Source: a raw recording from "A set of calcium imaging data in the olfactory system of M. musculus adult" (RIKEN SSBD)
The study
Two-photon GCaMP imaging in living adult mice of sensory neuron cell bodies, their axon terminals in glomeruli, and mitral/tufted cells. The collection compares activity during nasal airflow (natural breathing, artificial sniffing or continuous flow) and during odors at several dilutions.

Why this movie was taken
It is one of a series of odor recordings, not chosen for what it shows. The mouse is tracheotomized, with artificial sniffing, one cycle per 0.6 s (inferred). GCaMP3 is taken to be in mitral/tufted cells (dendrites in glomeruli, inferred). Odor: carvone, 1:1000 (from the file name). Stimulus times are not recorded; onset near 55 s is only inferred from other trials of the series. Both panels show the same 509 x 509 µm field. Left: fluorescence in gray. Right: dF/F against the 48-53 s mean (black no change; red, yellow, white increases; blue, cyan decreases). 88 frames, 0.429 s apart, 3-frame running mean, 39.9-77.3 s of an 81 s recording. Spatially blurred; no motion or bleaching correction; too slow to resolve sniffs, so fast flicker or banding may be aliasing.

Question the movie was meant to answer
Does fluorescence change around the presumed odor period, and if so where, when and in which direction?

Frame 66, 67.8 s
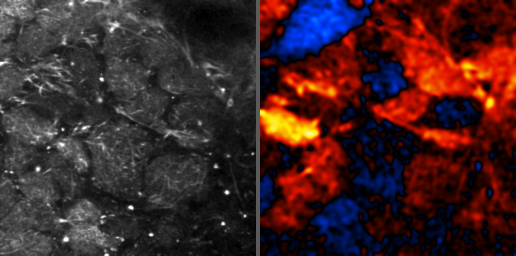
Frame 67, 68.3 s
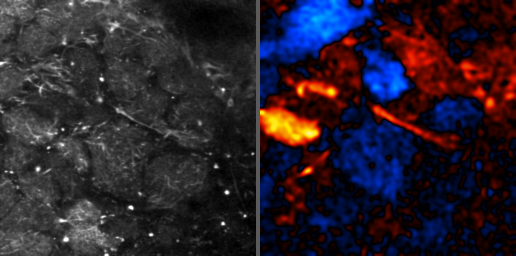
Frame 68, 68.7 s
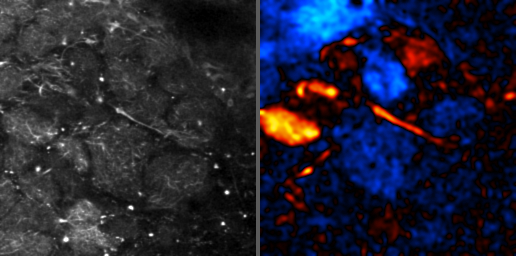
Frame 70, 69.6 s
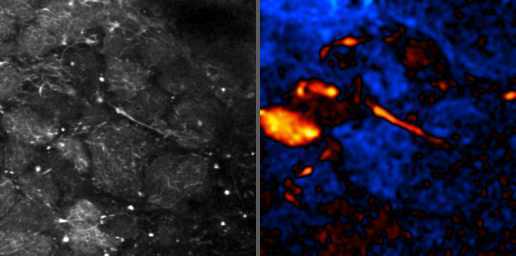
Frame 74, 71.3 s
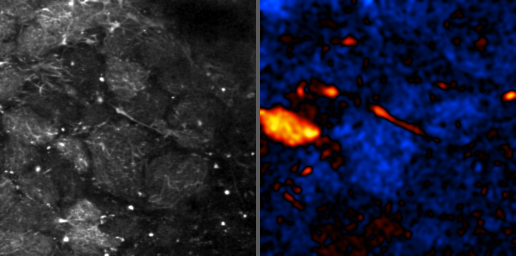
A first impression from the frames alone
One glomerulus stays excited more than nine seconds after the others empty. Seen: almost every other responder reaches or passes reference by about 69 s, but this whole glomerulus holds near 58% until about 71 s and is still about 37% above reference at 77.3 s. It also declined least during the presumed odor. The notes say the persistence repeats in other carvone trials. Established: GCaMP3 decay is far shorter than this, and mitral/tufted activity can outlast an odor. Inference: retained carvone on high-affinity receptors, poor adaptation or self-sustained mitral/tufted firing could cause it; a selective afterimage would keep information about a past odor.

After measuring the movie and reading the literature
One smell unit stays active after odor ends
In one mouse smelling carvone, 1 of 8 excited glomeruli measured stayed bright for about ten seconds after the others had switched off, in all three trials opened, for a reason these movies cannot identify.

Why this glomerulus stays on cannot be told from these movies: sensory terminals, odor at the nose, a bulb block and a blank are all missing. That it stays on is clear.

When carvone ends, 1 of 8 excited regions measured stays above reference, in 3 of 3 trials; the other seven are at or below it. The elongated glomerulus at the left edge holds 0.51 at 70-71.5 s and 0.33 at the end of trial 8, against pre-odor noise of 0.013. About 26-32% of its signal goes quickly at offset; the rest decays over 14-24 s, depending on trial and fit start. A tile count finds persistence only there and on one small compact object; thin processes also outlast the offset for a few seconds.

Could processing have made this? The 3-frame mean blurs timing by about a second, the spatial blur by a few µm, and the file ends at 77.3 s. None can create a ten-second tail with dark surroundings, but the excerpt hides its end, and detector offset affects absolute dF/F. The frame mean also cuts the sniff alias about fivefold, so that test needs the raw recording.

The sniff alias near 0.66 Hz is about 2% here during odor and 0.25-0.56% after. Another glomerulus, midN, keeps 2.5-2.7%, so sniffing continued. Modulation in proportion to the remaining signal is rejected in trials 7 and 9, not in trial 8 (P = 0.14). Several results limit this. The glomerulus has little alias before odor, two other responders lose theirs at offset too, and half-windows read up to 1.33%, though without a peak at the alias. During odor its modulation is already low for its brightness. So an added, weakly modulated component fits; a switch at offset is not shown.

Tonic sensory drive (about 50%), self-sustained bulb firing (about 25%) and sniffed leftover odor (about 17%) remain. I rank them on prior plausibility and the alias test; the late half-rise gives no support to simple highest affinity, and the slow fluctuations do not separate bulb from nose.

The nearest paper opened, PMC13066794, reports odor-specific post-odor activity in mitral/tufted glomeruli, mainly inverted. A 2013 paper on a bulb odor afterimage could not be opened, nor could the source paper, whose Figure S4A-B may plot these traces. What may be new is one positive, weakly sniff-modulated tail. Deciding test: image sensory terminals of this glomerulus at sniff resolution with an odor trace, then block glutamate receptors in the bulb after offset.

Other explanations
1. Self-sustained mitral/tufted or tufted-cell firing in the glomerulus (about 25%, inferred). For: weak sniff alias in the tail; slow post-odor fluctuations shared by both halves (r 0.81-0.96) and only weakly repeated between trials (0.13-0.32). Against: halves correlate before odor too (0.78-0.81), and in some trials the fluctuations follow other regions (bl2 0.68, compact object 0.74 in trial 9). Residual SD rises only from 0.010-0.012 to 0.016-0.025, partly expected from a brighter signal. No test separates this from tonic sensory input.

2. Leftover carvone arriving with each sniff at levels only this receptor detects (about 17%). For: slow decay; carvone is oily (general knowledge); trial 8 is undecided. Against: low alias in trials 7 and 9. Very low doses may modulate weakly, which the proportional test does not cover.

3. Slow calcium clearance or unusual indicator kinetics here (about 5%). Against: regions with equal peaks fall within 0.65 s, and this one follows sniffs during odor.

4. Motion, focus, bleaching, scaling or splicing (about 2%). Against: checks.

5. A second delivery step after 67.6 s (about 1%): stimulus times are unrecorded, but the other seven go off together.

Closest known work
Nearest paper opened: PMC13066794 (passages). Two-photon imaging of mitral/tufted dendrites in mouse glomeruli (Thy1-GCaMP6f); odor-specific activity persists after offset, for up to the 50-s interval with repeated presentations. Same: cell compartment, post-odor afterimage. Differs: its OFF patterns are mainly inverted relative to ON; here one ON responder stays excited. What is left as new is this single case and its weak sniff modulation after odor, which the passages read do not describe.

Patterson, Lagier and Carleton 2013 (PNAS; not opened, known from its title in a check and from memory): olfactory bulb odor afterimage. Closest in concept; whether it shows a single glomerulus holding its ON response was not checked, so even the single case may be known.

PMC6597857 (opened, passages): artificial inhalation in mouse; some mitral excitatory responses outlast those of any sensory input, cause unclear. Differs: responses to single inhalations, not a tail of ten seconds.

PMC3578271 (opened, passages): juxtaglomerular neurons with OFF responses. Relevant to the compact late-rising object, not to the glomerulus.

PMC4585128 (opened by keyword only, no match): habituation of glomerular responses reflects reduced peripheral input. Related to adaptation, not to persistence.

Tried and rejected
Drift, duplicate frames, saturation and full-scale clipping of the right panel do not explain the signal. Spill from outside is rejected: the ring around is at -0.01 to -0.02. No carry-over between trials: reference brightness falls slightly, 0.122, 0.119, 0.117 (trial spacing unknown). Earliest onset as a sign of highest affinity was not found. Slow fluctuation as proof of network firing was judged too weak. Half-window alias fits were too short to decide: they gave up to 1.33% after odor, without a peak at the sniff alias. The claim of a switch from sniff-locked to tonic firing, in the earlier draft, was dropped. A guessed id for the Patterson paper failed.

